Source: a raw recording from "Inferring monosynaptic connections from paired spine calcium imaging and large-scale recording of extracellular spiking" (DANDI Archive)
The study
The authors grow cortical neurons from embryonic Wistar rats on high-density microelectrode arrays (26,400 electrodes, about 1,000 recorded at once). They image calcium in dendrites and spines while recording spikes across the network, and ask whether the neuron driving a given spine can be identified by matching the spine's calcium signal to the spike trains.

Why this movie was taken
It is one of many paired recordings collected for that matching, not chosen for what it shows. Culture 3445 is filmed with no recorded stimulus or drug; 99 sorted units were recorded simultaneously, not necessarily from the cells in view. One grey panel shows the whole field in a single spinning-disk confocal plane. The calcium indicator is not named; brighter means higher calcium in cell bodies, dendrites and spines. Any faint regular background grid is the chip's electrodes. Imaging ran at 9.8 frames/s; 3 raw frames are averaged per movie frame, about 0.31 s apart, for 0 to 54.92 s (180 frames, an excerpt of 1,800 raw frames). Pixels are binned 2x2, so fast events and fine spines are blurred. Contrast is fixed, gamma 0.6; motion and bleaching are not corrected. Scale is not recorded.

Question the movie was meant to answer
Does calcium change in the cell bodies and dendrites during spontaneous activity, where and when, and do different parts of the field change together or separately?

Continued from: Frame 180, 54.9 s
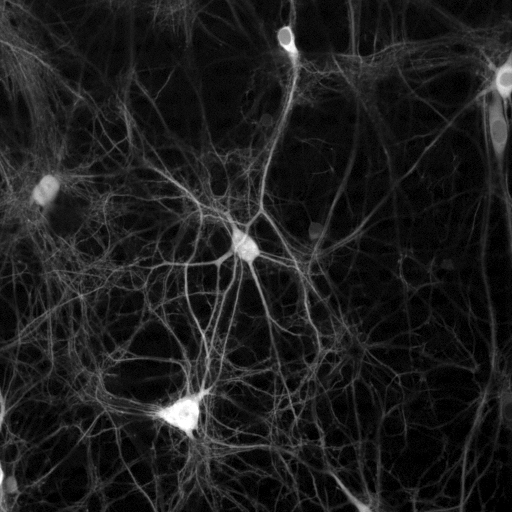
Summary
These rat cortical neurons form a recurrent, probably largely excitatory network that reignites itself about every 1.8 s. Spikes open voltage-gated channels, calcium loads soma and dendrites within one or two 0.3 s steps, and extrusion and uptake clear it: half the gain is lost in about 0.25 s in the thin processes and mesh, 0.5 s in the upper and right-edge cytoplasm and 0.7 s or more in the large triangular soma. The movie opens inside one burst, and 28 field-wide or partial rises follow or include it, among them 0.3, 2.8, 5.2, 6.7, 9.8, 11.7, 14.1, 16, 18.1, 19.6, 31.0, 32.8, 45.1, 46.9 and 54.3 s. Nearly all accompany a network firing peak on the electrode array, usually within about 0.3 s, and the highest array peaks (0.0, 2.7 and 32.6 s) go with the largest rises. The longest pauses, about 3 s, precede the bursts at 9.8 and 45 s. In other cultures, with inhibition blocked, short-term synaptic depression is thought to end such bursts (PMC3795681); it was not tested here.

Recruitment varied. The upper neuron hardly joined at 9.8, 18.1 and 31.0 s; the triangular neuron fired extra transients, for instance at 0.9, 17.2 and 53.1 s. Position and focus were stable and bleaching was slight.

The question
Yes: calcium changes repeatedly in cell bodies and dendrites. Most visible neurons, including the central neuron and the spindle cell, and the fine mesh usually rise together, within one or two frames. The central neuron's dendrites gain up to about twofold in a burst, but its bright soma only 10 to 30%, which makes its part easy to overlook. The clearest separations are single cells acting alone: the central neuron at 1.2, 2.1, 4.0, 7.7 and 11.4 s, a process along the right margin at 11.0 s, the triangular neuron at 17.2 s, and the upper neuron at 35.3 s, just after a partial burst that left it out at 34.7 s. Within one cell, soma and branches usually change together, so its arbor can be traced by its timing. The movie answers the question partly: whole-cell and network timing is clear, but single spikes, spines, firing order within a burst and local dendritic input are not resolved.

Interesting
1. The central neuron joins the bursts and often starts early. Its leftward dendrite was already climbing one frame before about 12 of 27 bursts, against 2 to 5 for the other cells measured, and its whole arbor lit alone at 11.4 s. Other cultures contain leader neurons that fire first in network bursts (PMC3704672); this could be one, or simply a cell that fires often. Confidence is low to moderate. Match it to its array unit, test its lead at spike resolution, then stimulate or silence it.

2. About a second after some bursts (4.0, 7.7, 12.9 and 41.1 s) the central neuron rises again, most strongly in the near half of its stout downward dendrite, whereas at 2.1 s the leftward branches gain more. Some of these events may include local dendritic input or plateau potentials. Confidence is low, because each rides on a decay. Image these branches at full frame rate, with NMDA receptors blocked for comparison.

3. The nuclear signal of the upper and right-edge neurons decays more slowly than their cytoplasm (half-decay about 0.65 to 0.85 s against 0.5 s), and the right-edge nucleus stays raised when bursts come close together. Nuclear calcium might integrate burst history and influence transcription. Confidence is low to moderate, since out-of-focus cytoplasm could contribute. Use a nucleus-targeted indicator with thinner optical sections.

4. Recruitment changes from burst to burst: the upper neuron is nearly absent at 31.0 s, surges at 32.8 s, then fires alone at 35.3 s. Different initiation sites or synaptic depression could explain this. Confidence is high for the variation, low for the cause. Map burst origins with the array spikes, then stimulate different sites at controlled intervals.

